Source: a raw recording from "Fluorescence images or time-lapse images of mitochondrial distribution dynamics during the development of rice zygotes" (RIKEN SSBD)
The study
The authors image mitochondria by confocal microscopy in isolated living rice (Oryza sativa japonica) egg cells and zygotes. Other recordings in the collection show egg cells stained with a mitochondrial nucleoid dye, with or without the actin inhibitor latrunculin B.

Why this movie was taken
It appears to be the collection's one time-lapse field of zygotes, to follow mitochondrial distribution after fertilisation. It shows several zygotes or very early embryos, labelled 20.5 h after gamete fusion (in vitro fusion, inferred); which cell or frame that age refers to is unknown. No treatment is recorded. Left panel: magenta is MitoTracker Red (mitochondria); green is chromatin, inferred to be histone H2B-GFP. Whether every cell carries the green marker is unknown. Right panel: transmitted light, same field. There are 10 frames at an unknown interval, so no rates can be given. Each panel is 135 µm wide (0.225 µm per pixel). It is probably a single focal plane, so structures may lie outside it or move in and out of it. Images were lightly smoothed and shown at fixed contrast, without registration or bleaching correction.
Question the movie was meant to answer (inferred): how are mitochondria distributed in each cell relative to the chromatin, and does either distribution change over the recording?

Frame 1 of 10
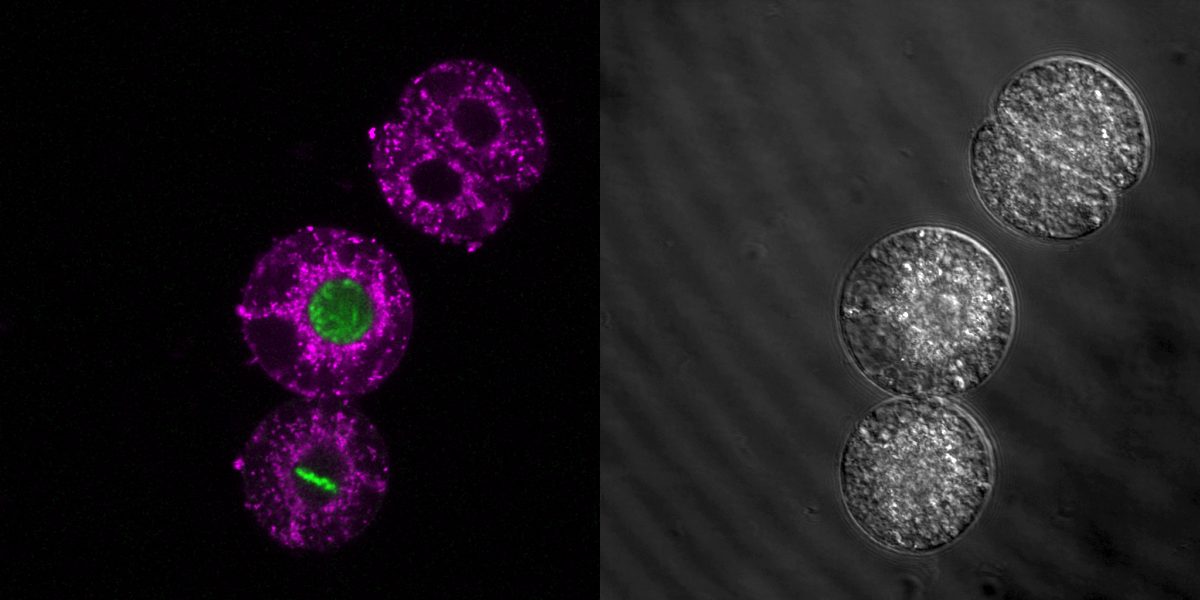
These are isolated rice zygotes approaching or passing through their first division, which in the plant normally yields a small apical cell and a larger basal cell. Mitochondria make ATP and carry their own DNA, so each daughter must inherit some. In plant cells, actin generally moves and positions mitochondria, while a microtubule spindle separates the chromosomes. MitoTracker Red shows where mitochondria sit, and the presumed H2B-GFP reports the nuclear stage, so the recording can ask whether the two change together.

The three specimens are at different stages. The middle zygote has an intact, round nucleus about 15 µm across; its coarse, thread-like chromatin suggests late G2 or early prophase, though one plane cannot settle this. Its mitochondria crowd around the nucleus and thin out toward the cortex, where dark areas are probably vacuoles. The lowest zygote is at metaphase: its chromosomes form a compact plate seen edge-on, and few mitochondria enter the surrounding clear zone, probably because the spindle excludes them. The uppermost specimen is notched on both sides and is probably a two-celled embryo. Mitochondria surround two dark, round areas, probably nuclei lacking detectable H2B-GFP, although vacuoles remain possible.

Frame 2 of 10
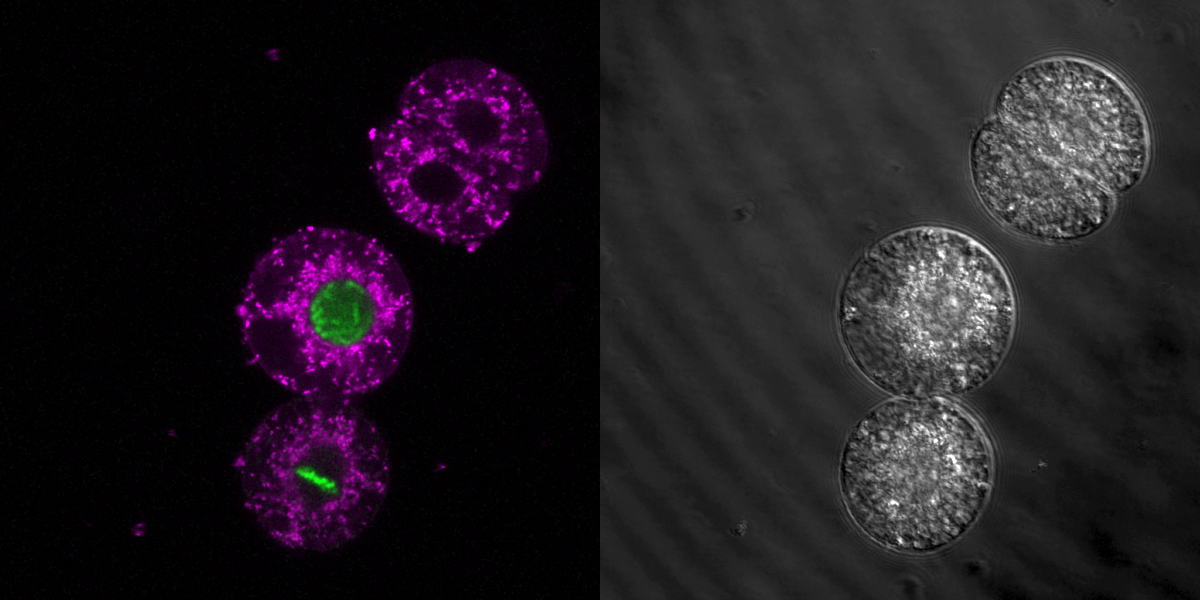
Individual mitochondria move while each cell keeps its overall arrangement. In the middle zygote, the MitoTracker pattern differs almost spot by spot from the previous frame, yet the dense perinuclear collar remains, as does the mitochondria-filled strand running between the probable vacuoles to the cortex. The collar is therefore probably maintained as mitochondria move through it, most likely along actin, although a small focus shift could also change which ones are seen. The nucleus stays round with thread-like chromatin, so this cell has not visibly entered prometaphase.

The lowest zygote is still at metaphase: its plate keeps the same position and tilt with no sister chromatids separating, and mitochondria still largely avoid the zone around it. Its chromosomes are probably awaiting release from the spindle checkpoint.

In the two-celled embryo, mitochondria have also rearranged and lie in coarser clumps, several of them between the two dark areas. Both dark areas keep their place and their border of mitochondria.

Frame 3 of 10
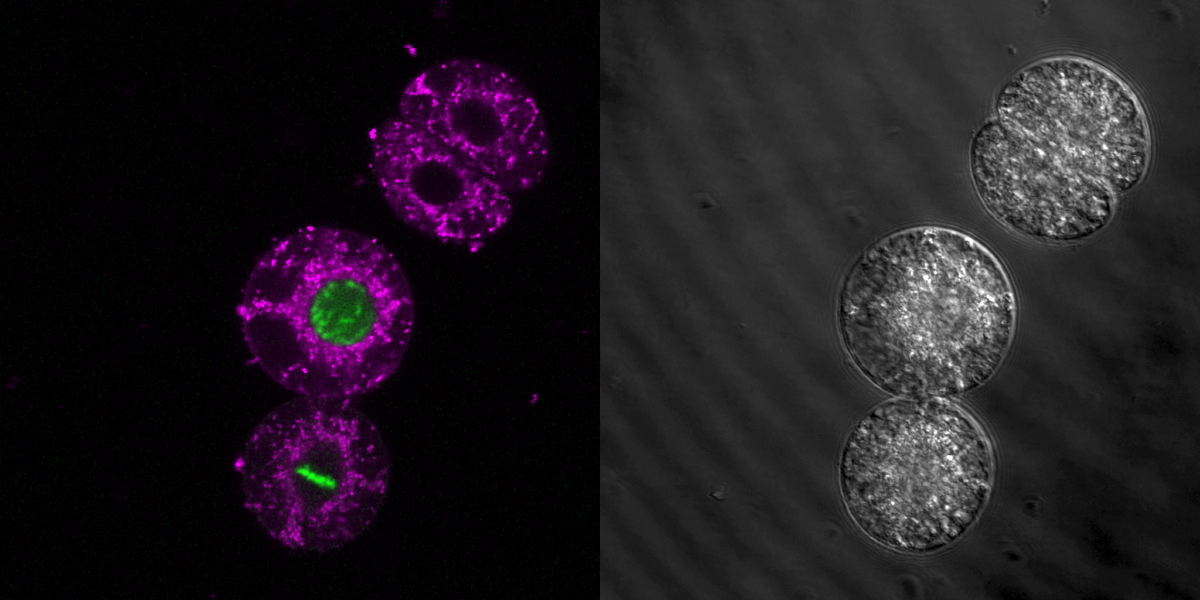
The two-celled embryo reorganises its mitochondria most over this interval. The coarse clumps of the previous frame give way to smaller, more scattered mitochondria, and in the upper cell a dense wedge gathers near the edge while others line up in single-file rows, one curving near the cortex. Such rows probably form where mitochondria follow actin cables or fill thin cytoplasmic strands squeezed between vacuoles, though a slight focus change could also have brought them into view. Both dark areas hold their positions through this reshuffling. With one in each cell, similar in size and each bordered by mitochondria, they are more convincingly nuclei without detectable H2B-GFP.

The middle zygote keeps its round nucleus, perinuclear collar and cortical strand while individual mitochondria change position. Most of its chromatin threads stay where they were and are not clearly more condensed, so the chromatin is held in place far more firmly than the mitochondria outside it, and the cell has not visibly advanced toward prometaphase. The lowest zygote remains in metaphase, its plate unsplit and still surrounded by a mitochondria-poor zone.

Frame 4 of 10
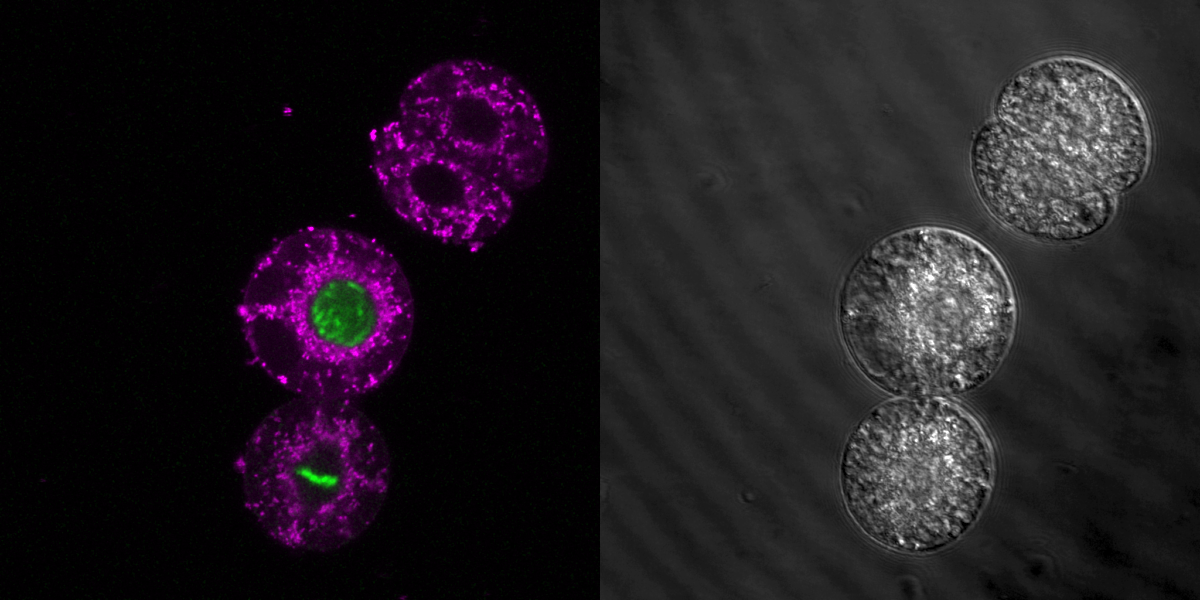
The middle zygote keeps its mitochondria concentrated around the nucleus, and the collar now looks more compact and continuous. A short radial file of mitochondria links it toward the cortex on the side facing the two-celled embryo, in addition to the persistent strand between the probable vacuoles. Such strands are probably cytoplasmic routes along which actin carries mitochondria between nucleus and cortex. The nucleus and a vacuole-like area are also clearer in transmitted light, so a small focus shift may explain part of the tightening. The chromatin remains thread-like within a round nucleus, showing no entry into prometaphase.

In the two-celled embryo, the curved cortical row and the dense cluster near the upper cell's edge have broken up, while both probable nuclei stay in place. Those alignments were therefore short-lived, or mitochondria left the focal plane.

The lowest zygote remains in metaphase. Its plate is slightly bent but unsplit, perhaps because individual chromosomes shift on the spindle, and mitochondria still avoid the surrounding zone.

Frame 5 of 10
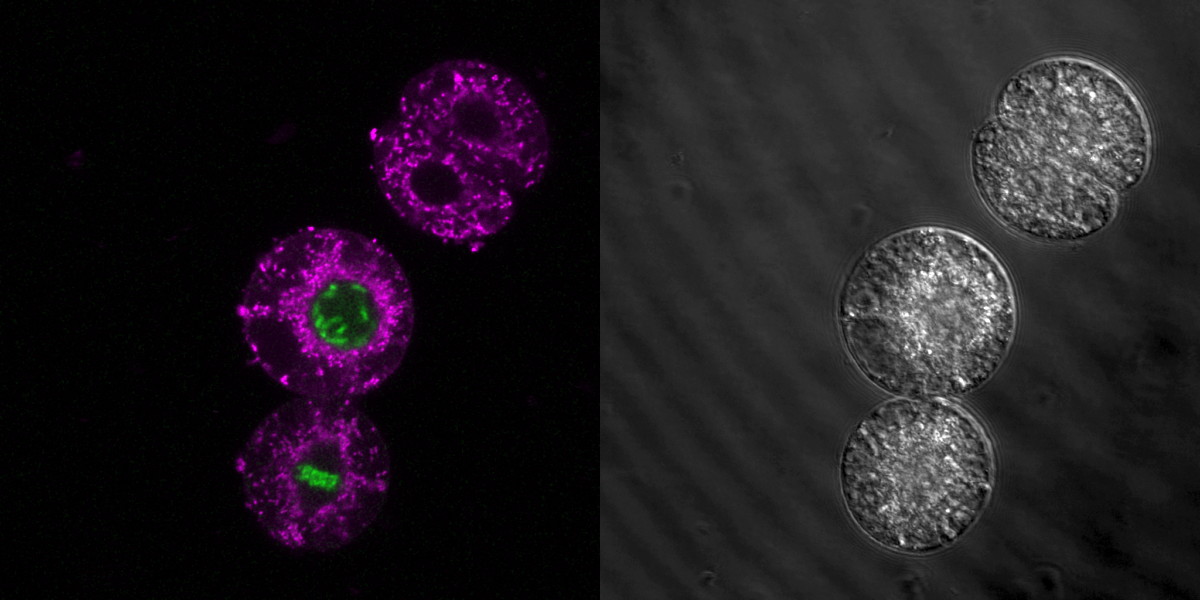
The lowest zygote has probably just entered anaphase. Its thin metaphase plate has become a broader band that looks like two closely spaced rows lying along the former plate, as expected when cohesin is cut and sister chromatids begin to separate. A tilt of the plate could also widen it, so clearer separation is needed to confirm this. Mitochondria still ring the spindle zone and have not visibly redistributed, so any chromatid separation has begun without an obvious mitochondrial response.

The middle zygote is now more convincingly in prophase. Its H2B-GFP signal has resolved into fewer, thicker segments, many along the nuclear edge, with a darker interior, consistent with condensin compacting chromosomes, although a focus shift could contribute. The nucleus remains round and excludes mitochondria, so its envelope is probably still intact. The mitochondrial collar persists, and the radial file toward the two-celled embryo has broadened.

The two-celled embryo keeps both probable nuclei while its mitochondria again change position.

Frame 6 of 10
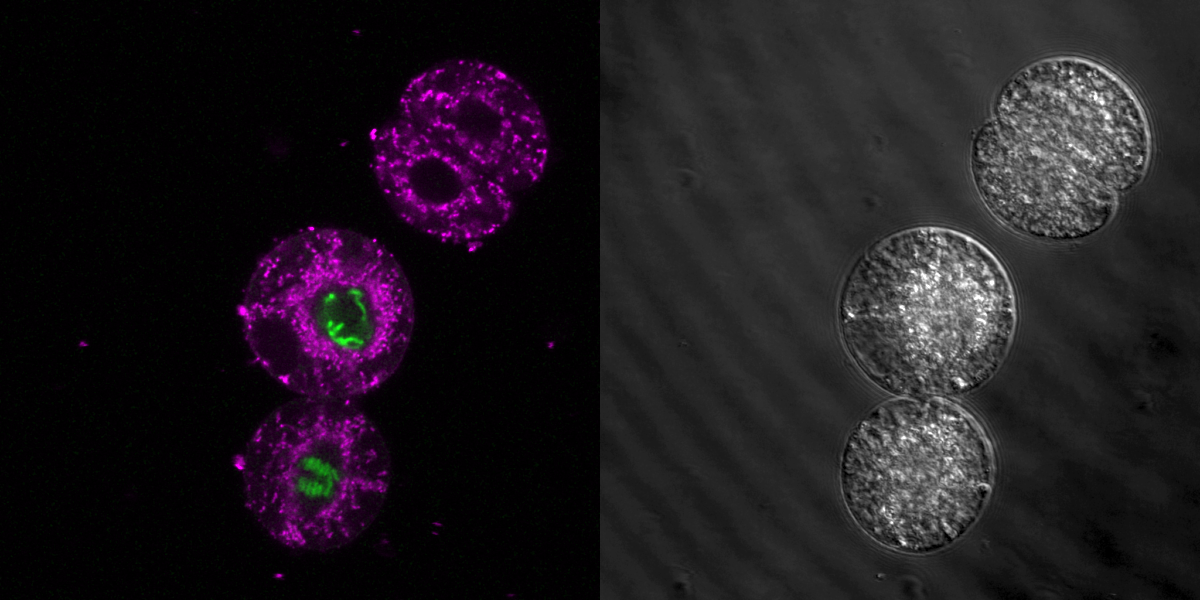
The lowest zygote is now clearly in anaphase. Its chromatin has parted into two roughly parallel sets about 4.5 µm apart, and finger-like extensions, including some that still nearly bridge the gap at one end, are probably trailing chromosome arms drawn out by kinetochore microtubules. Mitochondria still surround the spindle zone and have not visibly gathered between the sets, so chromatids are separating without an obvious mitochondrial rearrangement.

The middle zygote has advanced to late prophase or the start of prometaphase. Its chromosomes are thicker, brighter and mostly peripheral, standing out from a faint H2B-GFP haze that is still confined to the nucleus. The nuclear profile has shrunk by about a quarter and become oval, about 15 by 13 µm, which could mark an envelope close to breaking down. A shifted focal plane could also shrink the profile, although the mitochondria around it match the previous frame as well as in earlier intervals, which argues against a large shift. Mitochondria close in around the smaller nucleus but do not enter it.

The two-celled embryo keeps its lower nucleus closely rimmed by mitochondria; the upper one is less sharply outlined, probably through focus.

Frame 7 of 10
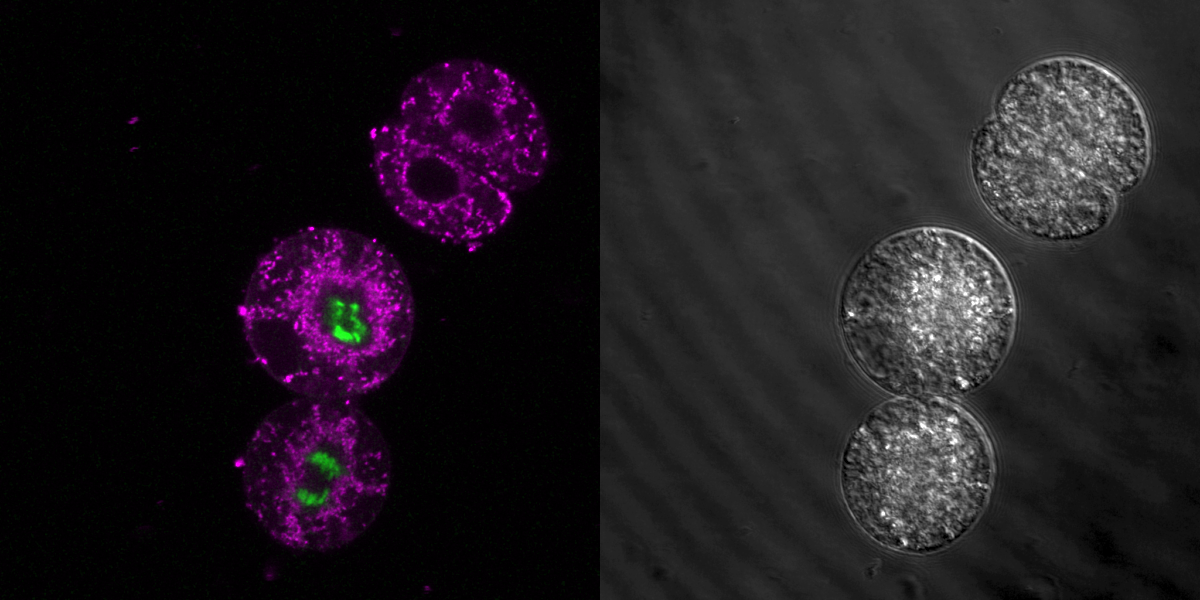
The middle zygote has probably entered prometaphase. Its chromosomes, which lined the nuclear edge in the previous frame, have drawn into a compact, irregular cluster, as expected when the nuclear envelope breaks down and spindle microtubules capture and gather them. H2B-GFP haze still surrounds the cluster, but without a smooth nuclear outline. The mitochondrial collar has moved in over the rim of the former nucleus, so the mitochondria-poor zone is about a quarter smaller than before and is now elongated. Mitochondria still stop short of the chromosomes, leaving a gap that resembles the zone around the lowest zygote's metaphase plate. A forming spindle and its associated membranes probably keep them out.

The lowest zygote has progressed through anaphase. Its two chromatid sets are now about 8.6 µm apart, nearly twice the earlier distance, with arms still trailing into the gap. Few mitochondria appear in that gap, while those beside it look slightly denser and the cytoplasm farther out to the sides slightly sparser, which may be the first mitochondrial response to anaphase.

In the two-celled embryo, mitochondria line the lower cell's edge facing its sister and trace curved rows, probably around vacuoles. The upper nucleus keeps its position but remains less sharply outlined than the lower one.

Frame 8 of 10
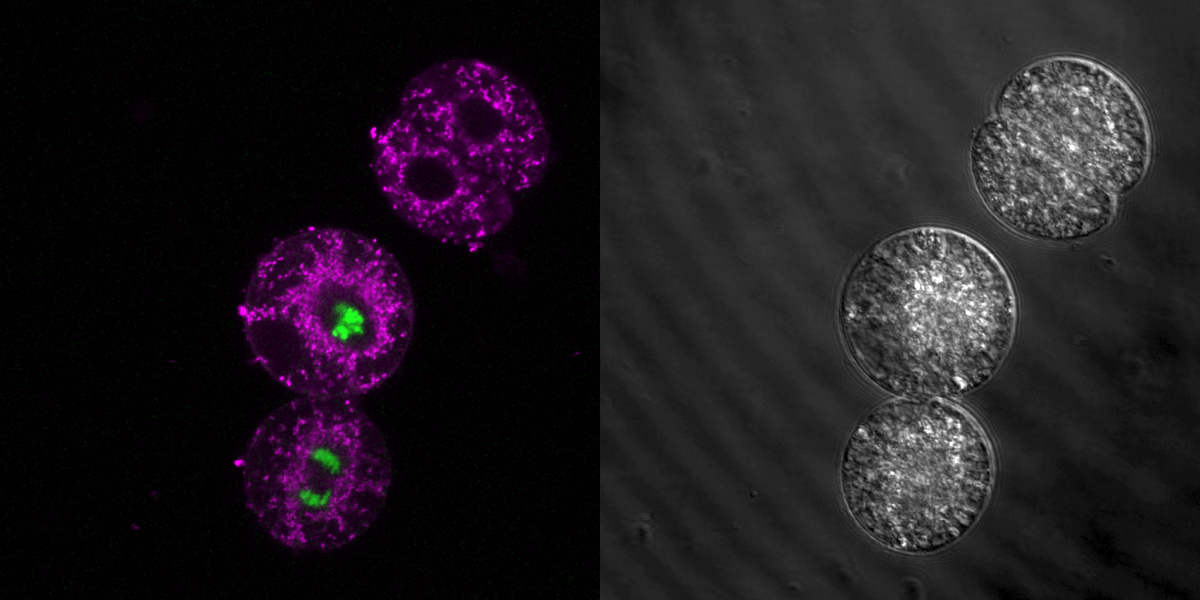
The middle zygote continues through prometaphase: its chromosomes have gathered into a tighter, knobbly cluster, and most of the H2B-GFP haze around them is gone. This strengthens the case for nuclear envelope breakdown, with spindle microtubules now probably drawing the chromosomes together, although no plate has formed. The mitochondria-poor zone keeps its reduced size, about 14 by 9 µm, and is wider on one side of the cluster. Its long shape precedes any plate, so a spindle is probably already setting an axis. The collar and the strand to the cortex remain, showing that this arrangement outlasts the intact nucleus.

The lowest zygote is in late anaphase. Its chromatid sets are only slightly farther apart, about 9.4 µm, and more compact, with fewer arms trailing into a clearer gap. Its mitochondria are now rearranging more than they did at metaphase: they are denser beside the gap, while the cytoplasm farther out and a cluster near the cortex have thinned. The middle zygote's mitochondria show no such increase in turnover, so this response probably belongs to anaphase in this cell, though a focus change confined to it is possible. Hazy MitoTracker signal in the gap shows no distinct mitochondria and may come from above or below the plane.

In the two-celled embryo, the curved rows and the lining of the lower cell's edge have dispersed into scattered mitochondria, or left the focal plane. Both nuclei persist, the upper one again sharply bordered.

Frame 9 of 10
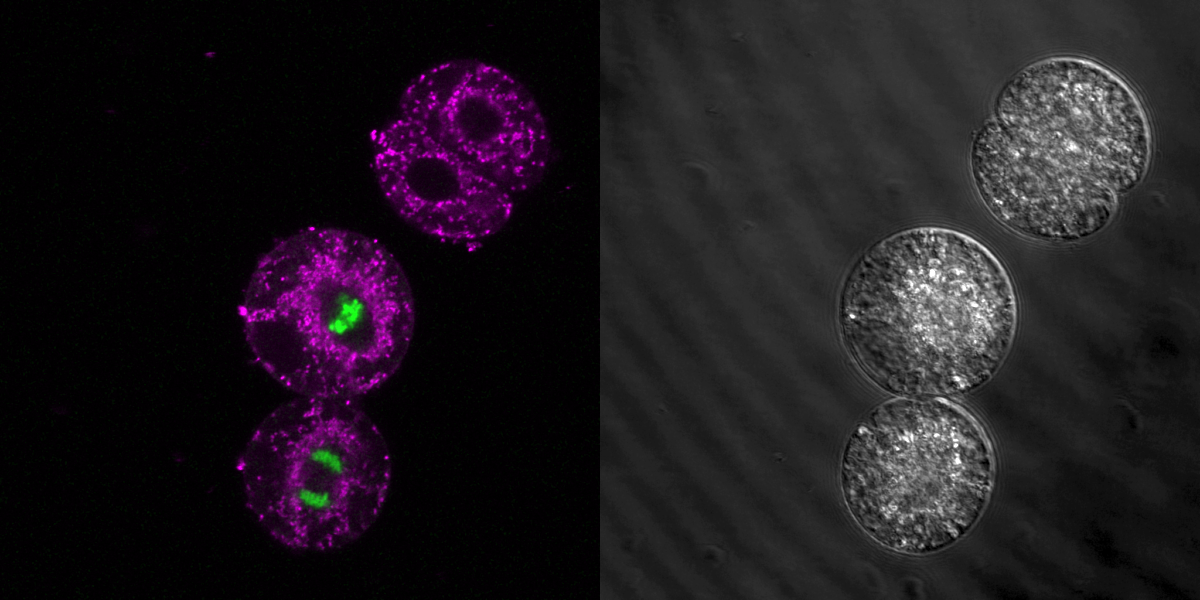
The middle zygote is aligning its chromosomes toward a metaphase plate. The knobbly cluster of the previous frame has lengthened into a thick, oblique bar, with a fainter lobe on one flank that is probably chromosomes not yet aligned or out of focus. The mitochondria-poor zone now extends from both broad faces of the bar, with its long axis roughly perpendicular to it, where the two halves of a bipolar spindle would lie. This supports exclusion by the spindle rather than a leftover nuclear space. The surrounding collar and cortical strand persist.

The lowest zygote has probably finished anaphase movement and may be entering telophase: its chromatid sets stay about 9.4 µm apart and have become compact, smoother bars with almost no trailing arms. Mitochondria line both sides of the gap and remain sparse in the cytoplasm farther out, without massing between the sets, and no new cell wall is visible.

In the two-celled embryo, mitochondria rim the upper nucleus more closely and outline a small ring near that cell's cortex, probably around a vacuole. Both nuclei remain in place.

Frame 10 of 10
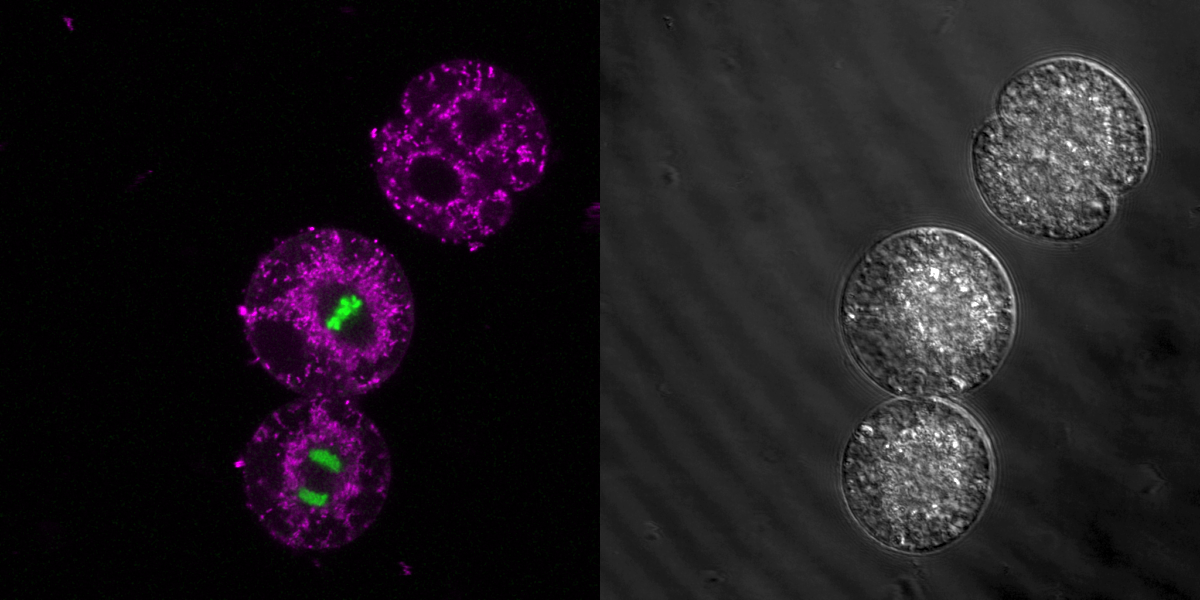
The middle zygote has nearly completed chromosome alignment. The faint lobe beside the bar is gone, leaving a straighter, narrower and still knobbly plate about 10 by 4 µm, probably at or close to metaphase. A mitochondria-poor zone flanks both faces of the plate and runs nearly perpendicular to it, which fits a bipolar spindle, and the dense collar outside it persists.

In the lowest zygote, the chromatid sets are no farther apart than before and have become smoother bars, with the trailing arms now drawn in. Telophase is probably starting, although no reformed nuclei or new cell wall can be seen. Mitochondria now form dense bands on both sides of the gap, strongest on one, and have largely left the cytoplasm farther out to the sides. They have not gathered behind the chromatid sets or in the gap, where the phragmoplast that builds the new wall would form. This probably places mitochondria next to the future division plane, within reach of both daughters, though one plane cannot show the whole cell.

In the two-celled embryo, mitochondria now outline rounded areas, probably vacuoles, on both sides of one notch, while both nuclei stay in place.

Across the recording, then, mitochondria stay outside the nucleus and spindle, but their arrangement follows mitosis: the collar closes in after nuclear breakdown in the middle zygote, and mitochondria draw in beside the separating chromatids in the lowest. The movie ends before cytokinesis can show how they are inherited.

